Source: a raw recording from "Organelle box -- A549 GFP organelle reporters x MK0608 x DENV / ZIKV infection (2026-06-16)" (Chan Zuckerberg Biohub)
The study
Live A549 human lung adenocarcinoma cells carrying one GFP organelle marker and one mCherry virus reporter are filmed with or without virus, in DMSO vehicle or the antiviral MK-0608 (30 uM), which blocks viral genome replication. The SEC61B set covers uninfected and Zika-infected wells, each with either treatment.

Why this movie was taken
It is one of 16 fields of well C4, Zika virus with DMSO; fields of a well may overlap and are not independent replicates. Top left: GFP-SEC61B (endoplasmic reticulum), maximum projection that may not span the whole cell depth. Top right: label-free phase, one plane. Bottom left: mCherry pAL17, a ZIKV translocation sensor; from general knowledge, not the record, such sensors are anchored in the endoplasmic reticulum and move to the nucleus when cut by the viral protease. Bottom right: merge, GFP green, mCherry magenta. Spinning-disk confocal, 0.353 µm per pixel; gamma 0.7, fixed contrast, bright parts can saturate. Only 4 frames, at 0, 6, 12 and 18 h after the first; filming began a few hours after virus was added (exact time and dose not given). Cells can move, divide or detach unseen between frames. No correction for bleaching, drift or focus was added.

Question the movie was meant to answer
Do the endoplasmic reticulum marker, the sensor's location and brightness, and the cells' shape and number change over 18 h in a Zika-exposed, vehicle-treated well, and if so, when and in which cells?

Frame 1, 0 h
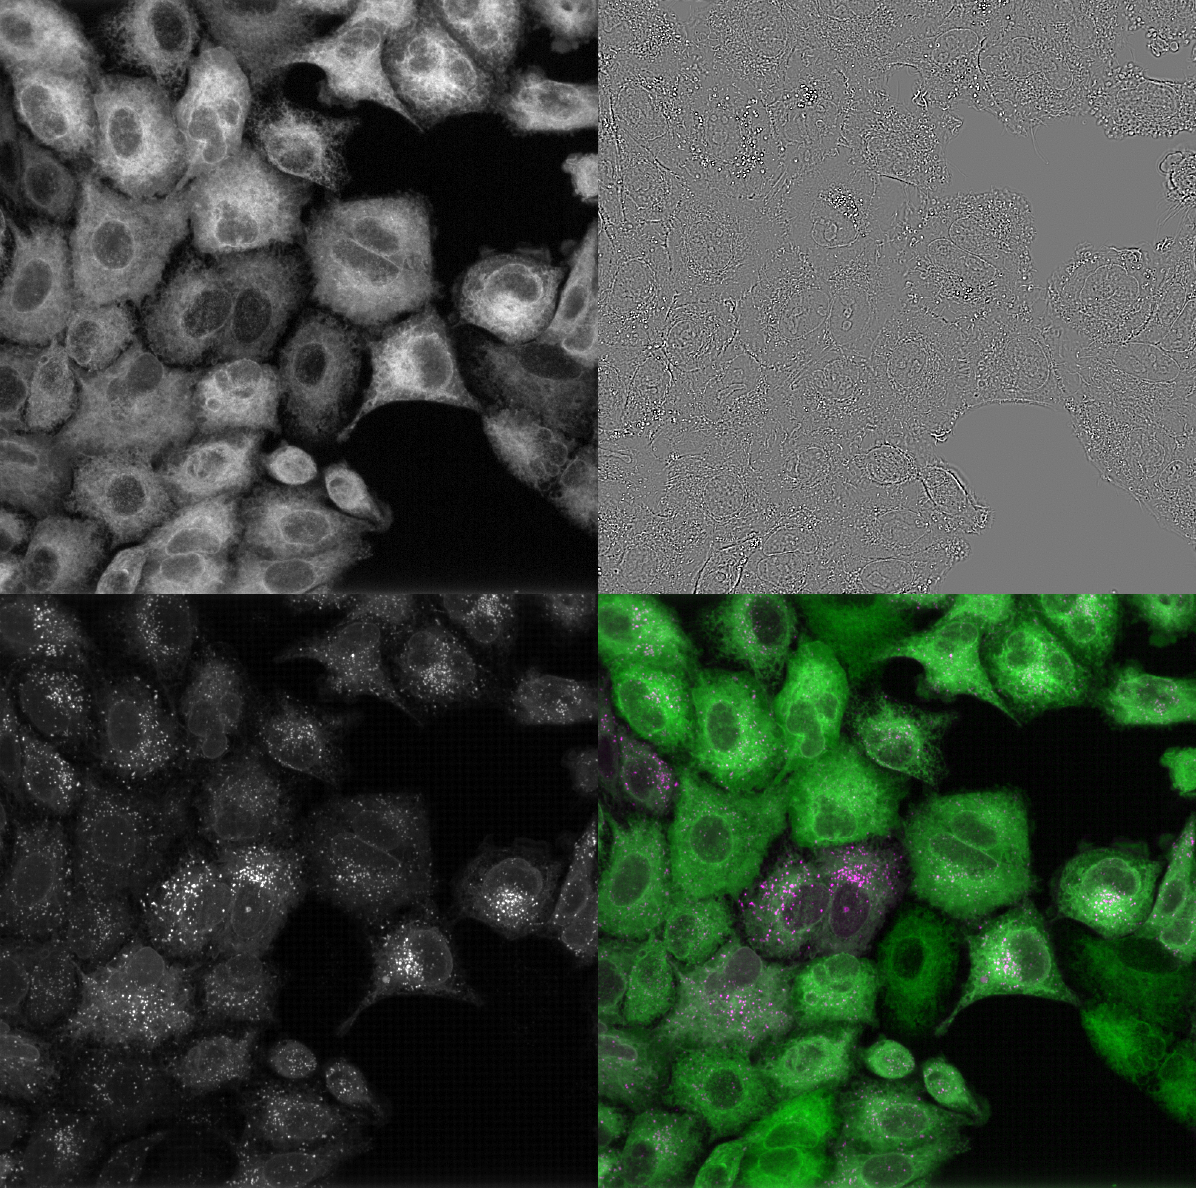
These A549 epithelial cells carry SEC61B, a subunit of the translocon through which new proteins enter the endoplasmic reticulum (ER), so the marker traces the ER and the continuous nuclear envelope. Zika virus is known to translate its polyprotein at this membrane, cut it partly with the viral NS2B-NS3 protease, and fold the ER into replication compartments. The sensor should stay ER-anchored until that protease releases its mCherry part to the nucleus. With only DMSO present, nothing blocks genome replication, so the movie asks which cells reach that stage and what happens to their ER and survival.

At this first time point the ER looks largely intact: most cells are spread and in contact beside open substrate, with SEC61B filling the cytoplasm, rimming the nuclei and resolving into a fine network at thin edges. It is not uniform, though. Two cells at the gap edge already hold a brighter ER patch and clustered sensor puncta beside the nucleus; uninfected A549 cells show similar mild patches, so these need not be viral. Several cells have lobed or paired nuclei, so irregular nuclei already exist here. Two small, rounded neighbours may be recent daughters, though no division was seen.

The sensor is mostly cytoplasmic, faint and diffuse with bright, often juxtanuclear puncta, perhaps mCherry held in lysosomes; uninfected cells have such puncta too. Its level varies widely, and some cells show almost none and cannot report infection. No nucleus is clearly filled; one strong expresser has modest nuclear signal with a brighter spot, which alone does not establish cleavage.

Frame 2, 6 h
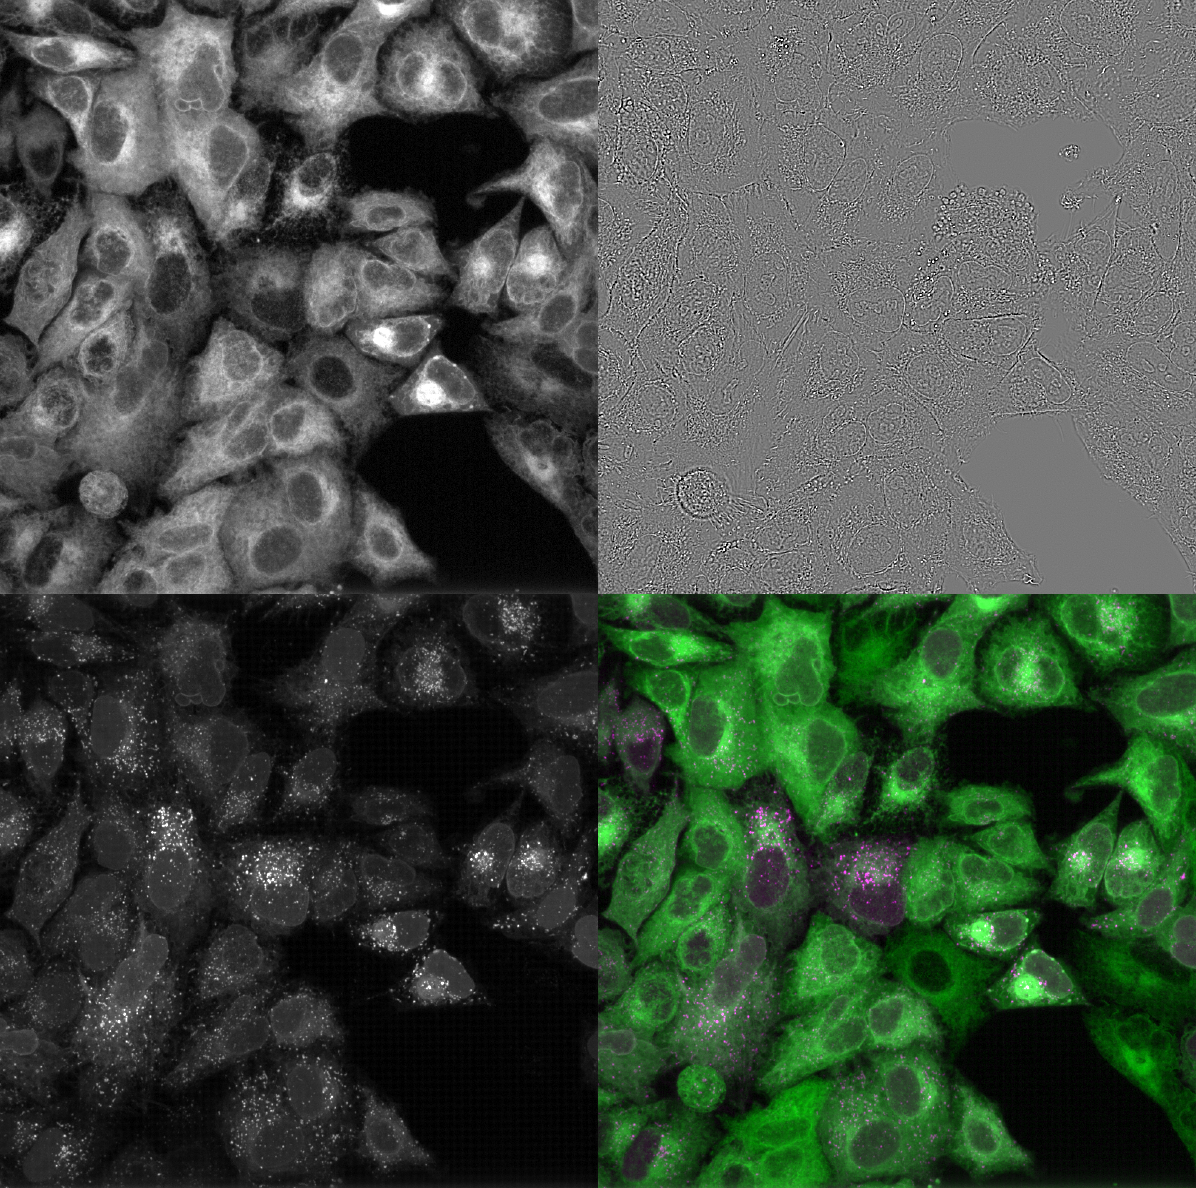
Infection is probably becoming visible, with a few cells gathering their ER beside the nucleus. Two small neighbours at the edge of the gap now pack SEC61B into a very bright juxtanuclear mass, with little left in the peripheral network; another adjacent pair and some upper cells show milder central concentration. The two pairs lie where single cells with milder ER patches sat at 0 h and may be their daughters, so part of this pattern could predate visible infection, although the masses are now denser than the patches in uninfected cells. Flaviviruses are known to concentrate host ER into perinuclear replication compartments (PMC10754076), though stress or cell contraction could contribute. No division was captured.

Several nuclei now show smooth mCherry above the thin peripheral cytoplasm, including the strong expressers and the cells with ER masses. The signal is modest: nuclear levels still overlap those of uninfected cells, puncta persist, and in the ER-mass cells the mass holds roughly two to three times more sensor than the nucleus. Cleavage is therefore possible but not shown, and most of the sensor is still with the ER. The sensor-poor cell between the strong expressers and the ER-mass pair keeps an ordinary ER.

Cells have moved and spread, and open substrate shrinks from about 19% to 12% of the field, so the layer is still closing its gaps. One rounded cell could be mitotic or detaching.

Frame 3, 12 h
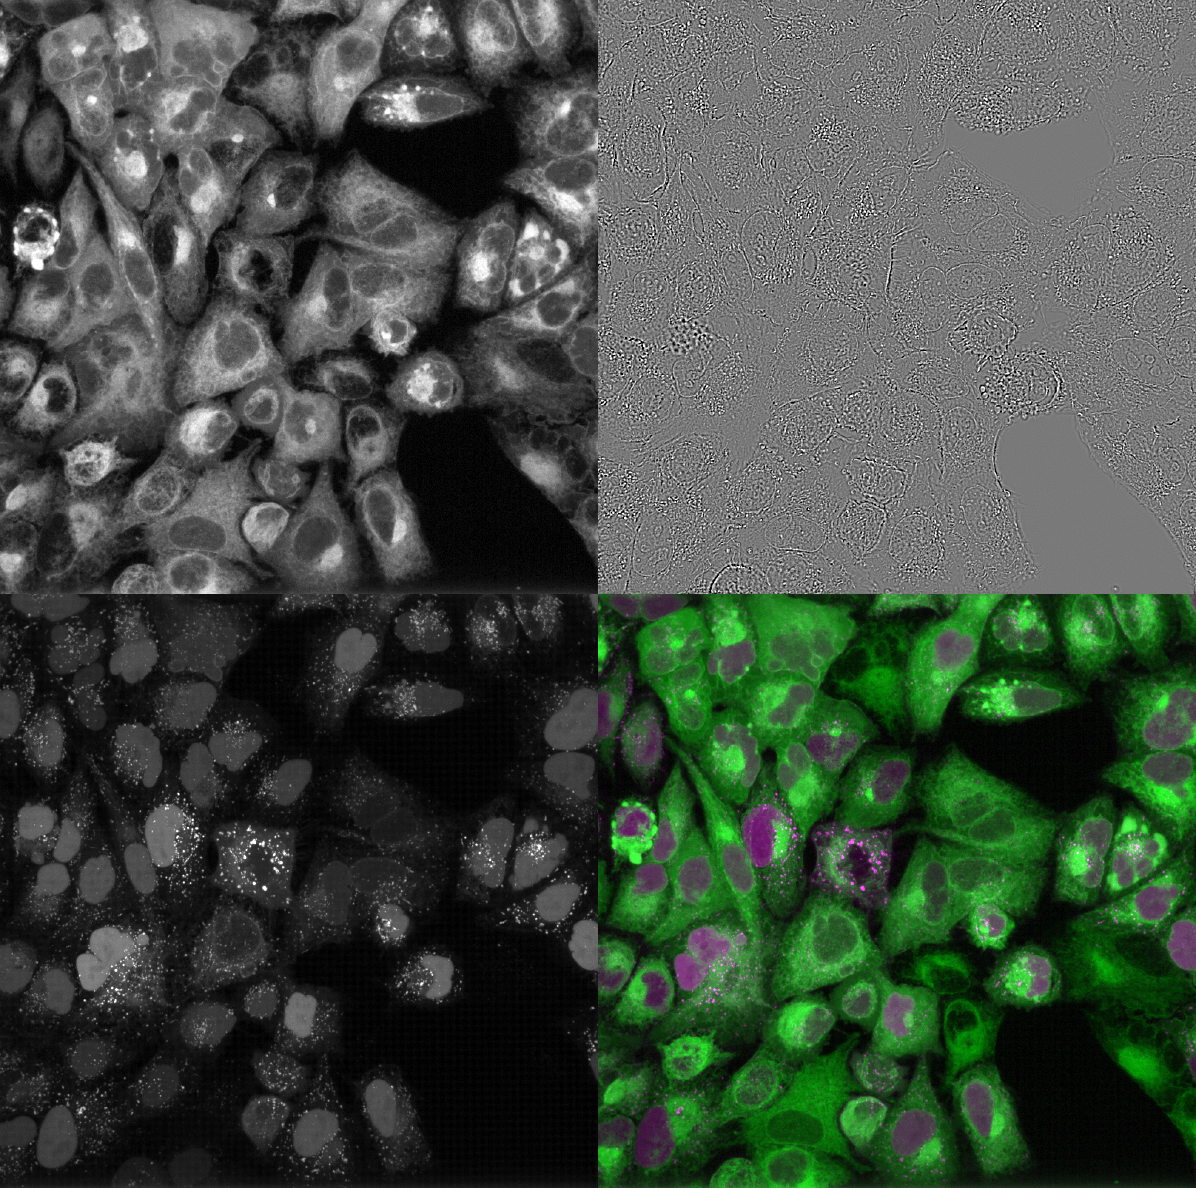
Infection has probably spread through much of the field over these six hours, with viral protease activity and ER reorganisation appearing together. Many nuclei now hold smooth mCherry several times above their cytoplasm and about twice the 6 h nuclear level, while cytoplasmic sensor falls by roughly a third, as expected if NS2B-NS3 has cut the sensor free rather than the cells simply making more. This is the first convincing sign of cleavage. Many of the same cells have drawn SEC61B into a dense juxtanuclear mass that often dents the nucleus into a kidney shape, consistent with replication compartments crowding it.

The response is uneven. Large cells beside the upper gap keep a mostly even ER and little nuclear sensor, so they may be uninfected, at an earlier stage or poor reporters; one of the lower two has begun a small juxtanuclear ER patch. One of the 6 h strong expressers now has a filled nucleus. The probable other is in mitosis: its ER surrounds a ragged, rimless clear zone in which phase shows condensed chromosomes, and the sensor is spread through the cytoplasm around them. With the nuclear envelope open, its dark centre says nothing about cleavage, but it shows that a cell in this exposed layer can still enter division.

The early pair with ER masses appears to have rounded and shrunk, with filled nuclei, and a few other cells carry swollen SEC61B globules or blebs. These may be early cytopathic changes or only reshaped ER; death is not shown and widespread cell loss is not evident.

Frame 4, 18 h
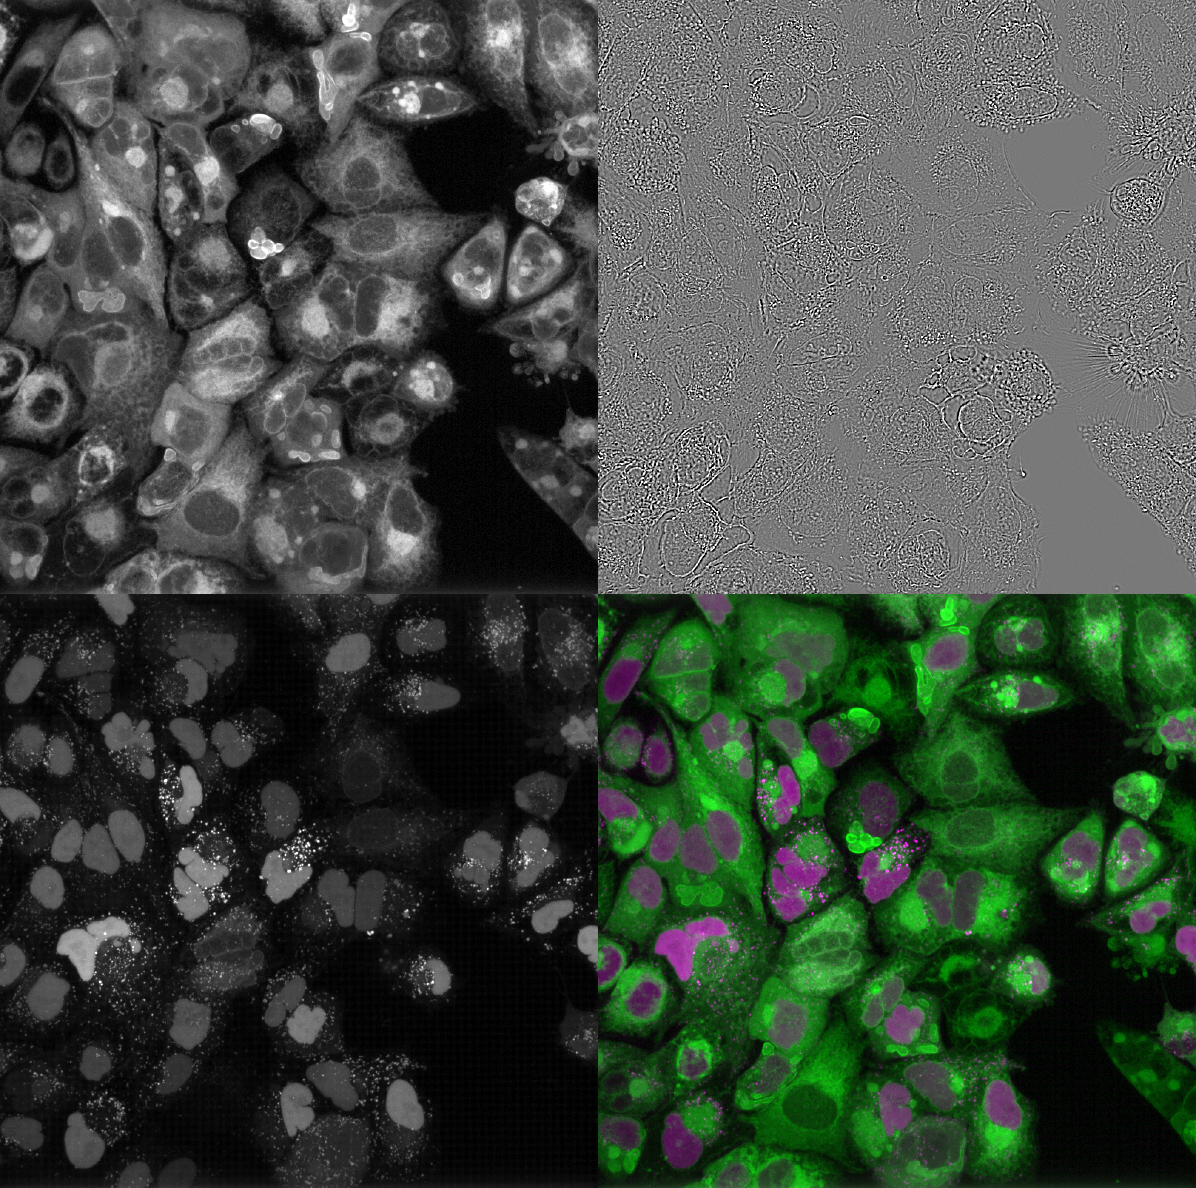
Infection probably advances through the layer, while injury begins to detach cells. Nuclei fill more brightly with mCherry as cytoplasmic sensor falls further, fitting continued protease cutting. Three strongly filled, puncta-rich cells now occupy the region where one filled strong expresser and the mitotic cell stood; two may be daughters of that division, though identities are uncertain. The lower pair of large cells beside the upper gap now gains clear nuclear sensor and large juxtanuclear SEC61B masses, extending the small patch one of them had, which suggests a later start. Their two upper neighbours stay even with dark nuclei. A third cell with a strongly lobed nucleus is also unchanged: it carries plenty of sensor, still in the ER and not the nucleus, and forms no dense mass, so lobing alone does not mark infection.

Several cells now carry smooth, bright-rimmed SEC61B lobes and loops, probably dilated or stacked ER. Uninfected cells with the same marker did not show them, so infection probably contributes, perhaps together with marker overexpression.

Cells along the gap edge have rounded or blebbed; one formerly spread, sensor-poor cell has retracted, leaving fine fibres and joining the two gaps. Two other sensor-poor cells have shrunk their ER toward the nucleus, with large clear spaces in or around them that could be vacuoles or gaps left by contraction. One of the early rounded pair is no longer evident, so it may have detached, but the globule-bearing cell of 12 h remains attached with smaller globules. The open substrate has stayed near 12 to 13% since 6 h, so the layer has stopped closing its gaps.

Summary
Zika virus makes and cuts its polyprotein at the ER, so this movie follows the ER translocon (SEC61B) alongside a sensor probably released to the nucleus by the viral protease. At 0 h the A549 cells are spread, with mostly even ER (two gap-edge cells already have mild juxtanuclear patches) and cytoplasmic, punctate sensor. By 6 h a few cells have gathered their ER into dense masses, but most sensor is still with the ER and nuclear levels overlap those of uninfected cells. By 12 h many nuclei hold sensor well above their cytoplasm while cytoplasmic sensor falls, often in cells whose dense ER dents the nucleus, as expected if protease activity and replication-site building advance together. One strong expresser is in mitosis then, so division has not stopped everywhere. By 18 h nuclei are brighter, ER masses and bright-rimmed lobes are common, and a late-starting pair has joined. A few gap-edge cells are rounded, blebbed or retracted, probably from cytopathic injury, yet most of the layer stays attached. Neighbours clearly progress on different schedules.

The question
Largely answered for this field. SEC61B shifts from a network to juxtanuclear masses in a few cells at 6 h, many at 12 h and more elaborately at 18 h. Sampled nuclear sensor is about level at 0 and 6 h, doubles by 12 h and reaches roughly three times its starting value at 18 h, while cytoplasmic sensor falls and puncta persist. Three sensor-bearing cells, two below the upper gap and one with a lobed nucleus, stay unchanged at 18 h, and sensor-poor cells cannot report. Rounding and retraction affect a minority, mainly at 12 and 18 h. Open substrate falls from about 19% to 12% by 6 h and then stalls; exact cell counts are not reliable. Comparison fields support a viral cause: in three uninfected fields (two DMSO, one MK-0608) nuclei stay low, dense ER masses and rimmed lobes do not appear, and gaps close fully by 18 h, whereas a second field of this well repeats the changes from 12 h. One Zika field with MK-0608 shows weaker, later nuclear signal and milder ER change, appearing mainly at 18 h, so the drug probably delays the response rather than abolishing it. These are few fields, and wells also differ in density. A related dengue sensor likewise moved to the nucleus from about 8 h after infection, together with rising perinuclear ER signal (PMC9640912).

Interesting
1. Some sensor-poor cells, such as one at the lower gap's far edge, build ER masses or globules from 12 h without nuclear mCherry. The sensor may therefore undercount infection. Moderately sure; staining for NS3 or double-stranded RNA afterwards would test it.

2. Smooth, bright-rimmed SEC61B lobes and loops appear by 18 h in several cells, distinct from the dense masses. They could be dilated or stacked ER; overexpressed ER membrane proteins can cause stacking in other cells (PMC2737311), but the uninfected fields with this marker lack such lobes, which favours a viral contribution. Sure of the structures, less sure of the cause; correlative electron microscopy and a low-expression or endogenous tag would help.

3. Adjacent cells often change together: the 6 h ER-mass pair, and later the lower pair beside the upper gap, while their two upper neighbours stay unchanged. Shared ancestry, local spread or chance could explain it. Weakly sure, with so few pairs; imaging every 10–15 minutes with lineage tracking, and blocking new entry with neutralising antibody, would distinguish them.

4. A strong expresser is in mitosis at 12 h, and three strongly filled cells stand in its region at 18 h. Infected cells may divide and hand protease and released sensor to both daughters, which would also explain matched neighbours. Sure of the mitosis, unsure of its infection and its daughters; the same frequent imaging would show it.

